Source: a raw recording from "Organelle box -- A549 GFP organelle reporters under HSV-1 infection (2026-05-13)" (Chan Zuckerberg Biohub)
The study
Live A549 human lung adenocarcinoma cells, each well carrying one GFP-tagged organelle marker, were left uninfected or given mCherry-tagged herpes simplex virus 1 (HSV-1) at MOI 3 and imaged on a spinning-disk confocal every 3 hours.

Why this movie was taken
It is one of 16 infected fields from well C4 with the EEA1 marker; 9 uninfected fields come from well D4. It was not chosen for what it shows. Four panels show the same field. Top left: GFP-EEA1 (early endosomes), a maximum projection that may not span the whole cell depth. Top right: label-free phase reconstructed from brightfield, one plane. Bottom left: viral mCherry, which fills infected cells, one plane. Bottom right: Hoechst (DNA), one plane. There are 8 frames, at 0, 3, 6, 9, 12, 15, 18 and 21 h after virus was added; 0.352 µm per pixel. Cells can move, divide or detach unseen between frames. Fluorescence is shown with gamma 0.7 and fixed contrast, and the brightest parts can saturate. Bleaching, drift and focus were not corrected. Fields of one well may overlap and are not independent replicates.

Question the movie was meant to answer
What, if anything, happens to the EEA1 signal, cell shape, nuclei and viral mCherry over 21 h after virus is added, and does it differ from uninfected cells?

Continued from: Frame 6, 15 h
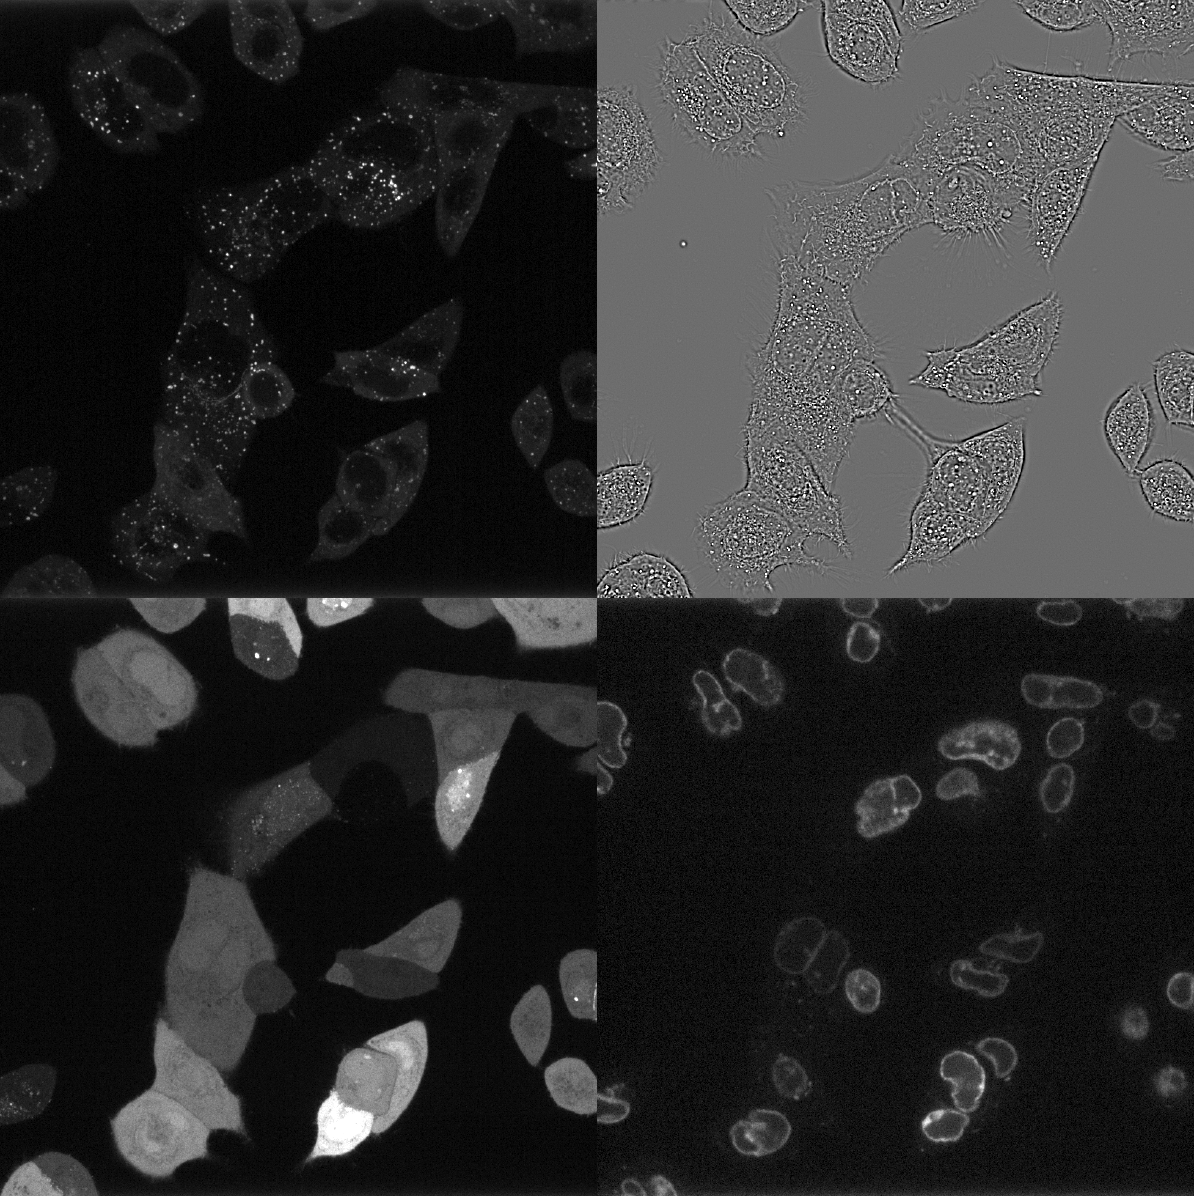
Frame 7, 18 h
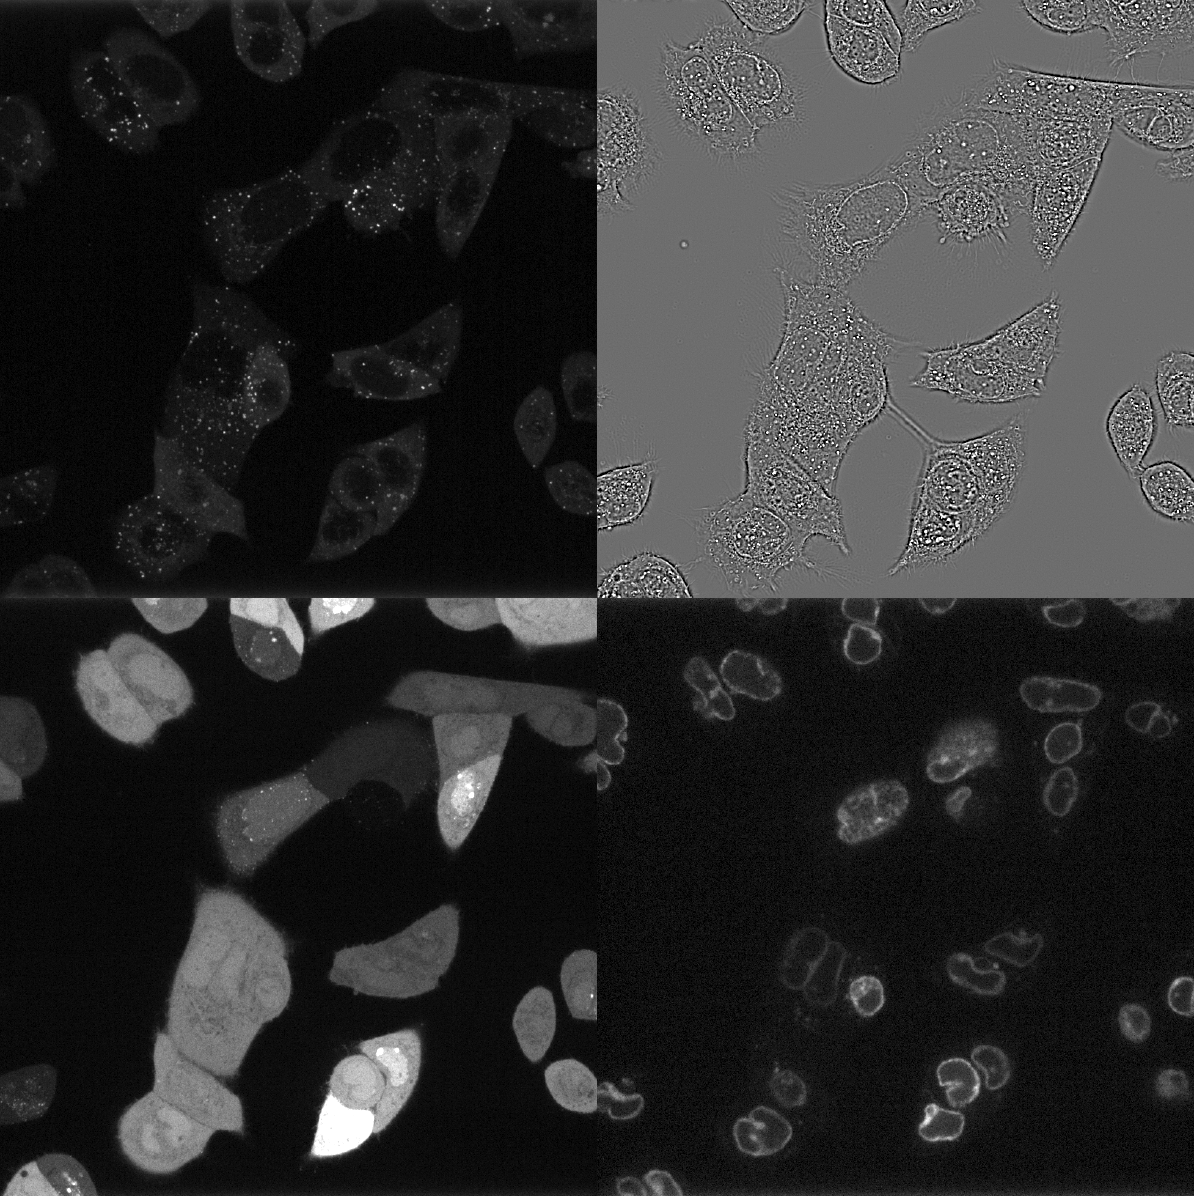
The late-infected cells are catching up with their neighbours. In the formerly spiky group the lower cell's mCherry has roughly doubled to match its upper partner, whose level barely changed, so the sharp border between them is no longer visible. The small cell beside the binucleate one has also risen steeply to match its brightened neighbour. HSV-1 glycoproteins gB, gD and gH/gL can fuse infected cells, but fusion is not shown here: mixed cytoplasm should have diluted the brighter upper cell, and EEA1 haze still changes abruptly where the cells meet. Two cells whose reporter happens to reach the same level would look like this. The lower-right trio and upper-left pair also keep distinct borders.

Nuclear remodelling has moved into the last cells. The left central cell's mCherry has risen, more in its nucleus than its cytoplasm, and that nucleus has swollen by about a quarter since 15 h into a smoother oval with patchy chromatin. Its large, faintly positive neighbour's nucleus now has a rimmed, hollow lobe, probably a growing replication compartment.

EEA1 puncta are finer in both of these cells, and bright puncta have roughly halved across the field since 15 h, while the tucked, still almost dark cell keeps large, clustered ones.

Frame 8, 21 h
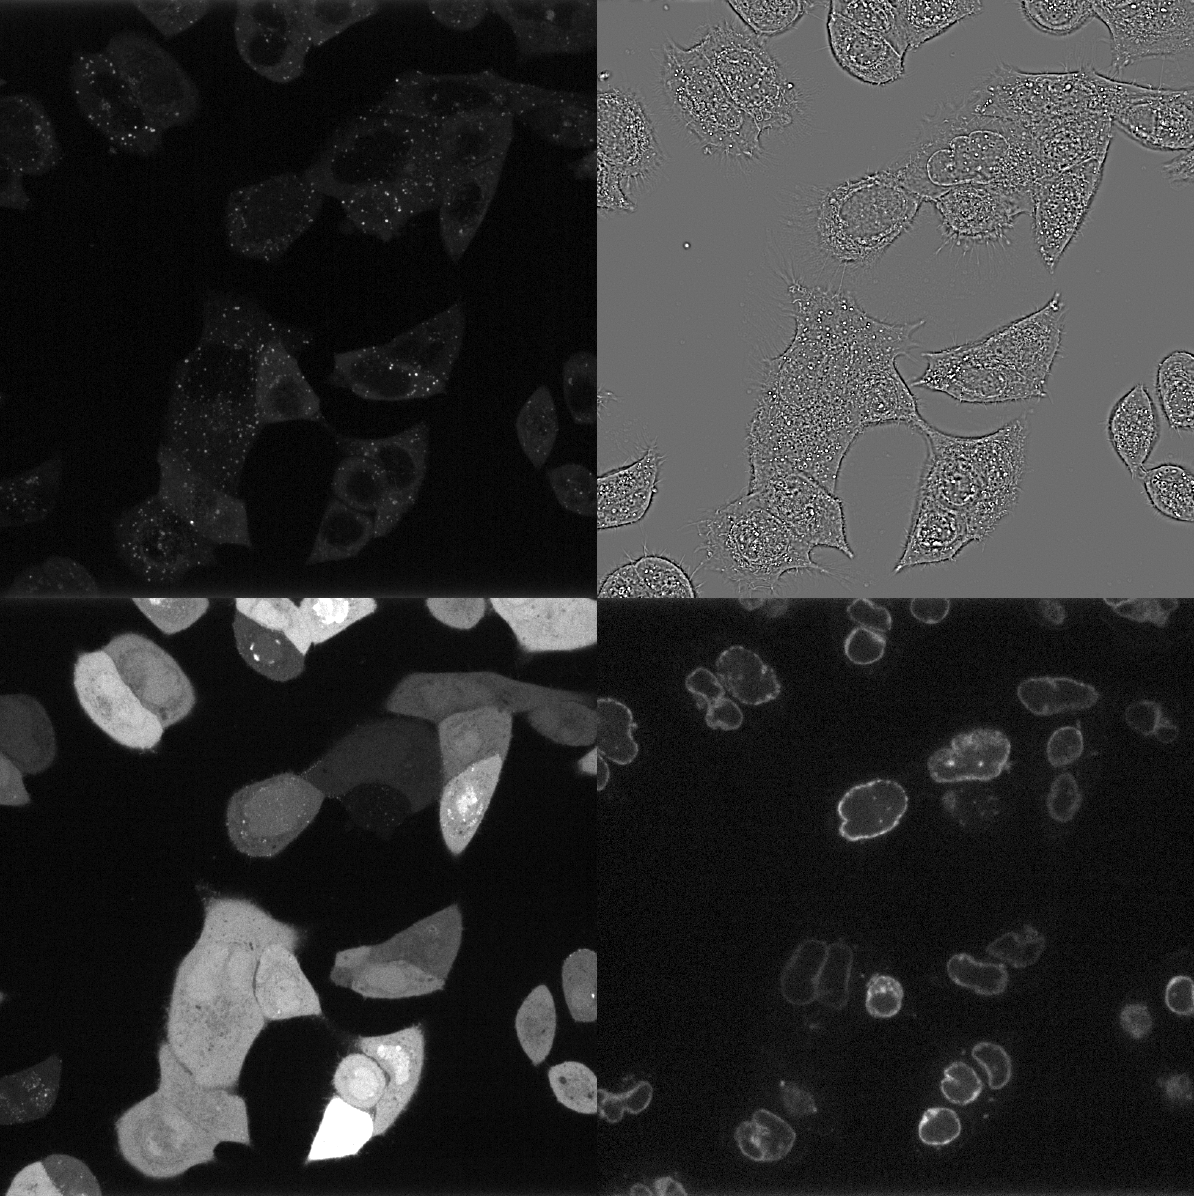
Neighbouring infected cells keep separate cytoplasms, each with its own reporter level. In the formerly spiky group the lower cell's mCherry has doubled again and now outshines its upper partner, which has stayed level, so a sharp border separates them. The small cell beside the binucleate one is also sharply bounded, and slightly brighter. Mixed cytoplasm would not readily unmix, so rising reporter levels, not fusion, explain the match at 18 h.

Nuclear remodelling has reached the last cells. The left central nucleus has become a hollow oval with a crisp chromatin rim, and its cell has rounded in, with sparser, dimmer EEA1 puncta. Its large, faintly positive neighbour's chromatin is now rimmed with bright clumps. The tucked cell shows faint mCherry, while its clustered EEA1 puncta have dispersed and become finer.

EEA1 has been largely lost from endosomes. Fine puncta persist in many infected cells, but bright ones have fallen to less than a tenth of their 0 h density, and the general haze has not risen to balance this, so EEA1 is probably lost from cells as well as from membranes. HSV-1 shuts down host gene expression [PMC7925104], which could lower EEA1 supply, but nothing here tests that. Uninfected fields of the same age keep bright puncta and textured nuclei, so bleaching or time in culture does not readily explain the change. Nearly all cells remain attached.

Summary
EEA1 cycles between cytosol and early endosomes, which it helps dock and fuse, while HSV-1 replicates its DNA in the nucleus and displaces host chromatin. At 0 h, spread island cells held many EEA1 puncta and mostly textured nuclei, without mCherry. By 3 h two cells showed faint mCherry and rimmed chromatin. Through 6 h cells retracted on fibres and separated, whether or not they were visibly infected. Viral expression then spread unevenly, reaching most cells by 12 h and the last, tucked central cell only faintly by 21 h, through delayed onset or secondary spread. Nuclei became rimmed or hollow, consistent with growing replication compartments, and some enlarged. Bright EEA1 puncta were already dwindling in early infected cells at 6 h, had halved across the field by 9 h, and by 21 h were under a tenth of their starting density, although the pace differed between cells. Two cells briefly drew EEA1 into lines around their nuclei at 12 h. A few cells re-spread from 12 h, but the field as a whole did not, and nearly all cells stayed attached. Infected neighbours kept separate cytoplasms.

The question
Yes, all four change, and the change differs from the uninfected fields checked (three of well D4). mCherry rises from undetectable to nearly every cell by 21 h; uninfected fields show none. Bright EEA1 puncta fall from about 38 to 3 per 1000 µm² of cell area, and similarly in two other infected fields, while uninfected fields stay near 30 to 40. That makes bleaching, focus or time in culture unlikely main causes. Single cells do not follow mCherry strictly. The haze does not rise overall, so EEA1 may be lost as well as released. Cell cover falls from about 71% to 55% of the field, while uninfected islands stay cohesive and fill in. Textured chromatin becomes rimmed or hollow; uninfected nuclei stay textured, their numbers rise by half to double, and they show divisions, none of which is visible in this infected field. Fields of one well are not independent, and D4 is a different well, so one infected well against one control well cannot exclude a well effect.

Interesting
1. Chromatin may remodel before mCherry is clear. One lower-right nucleus was rimmed at 3 h with reporter at its detection limit, and the binucleate cell's nuclei smoothed by 6 to 9 h, before its mCherry appeared at 12 h. Another lower-right nucleus became rimmed in the same interval as mCherry appeared. Viral replication may precede detectable reporter. Confidence is low to moderate; test with ICP4 and ICP8 staining, z-stacks and a polymerase inhibitor.

2. Retraction is early, widespread and partly reversible. Spiky and rounded cells later smoothed or spread despite rising mCherry. Uninfected islands did not break up, so inoculum exposure, or a response to virus entry, might release adhesions. The partial reversal is fairly certain, its cause is not; test with mock inoculum, UV-inactivated virus and paxillin imaging.

3. At 12 h the binucleate cell and the large central cell drew EEA1 into fine lines around their nuclei, mostly gone by 15 h. In other HSV-1 infections early endosomes gather beside the nucleus, microtubules bundle there, and endosomes later spread again [PMC7948757]. Endosomes may therefore have been drawn along microtubules, or cytoplasm compressed by swelling nuclei. The lines are clear in both cells, but their cause is not; test with faster z-stacks, tubulin labelling and nocodazole.

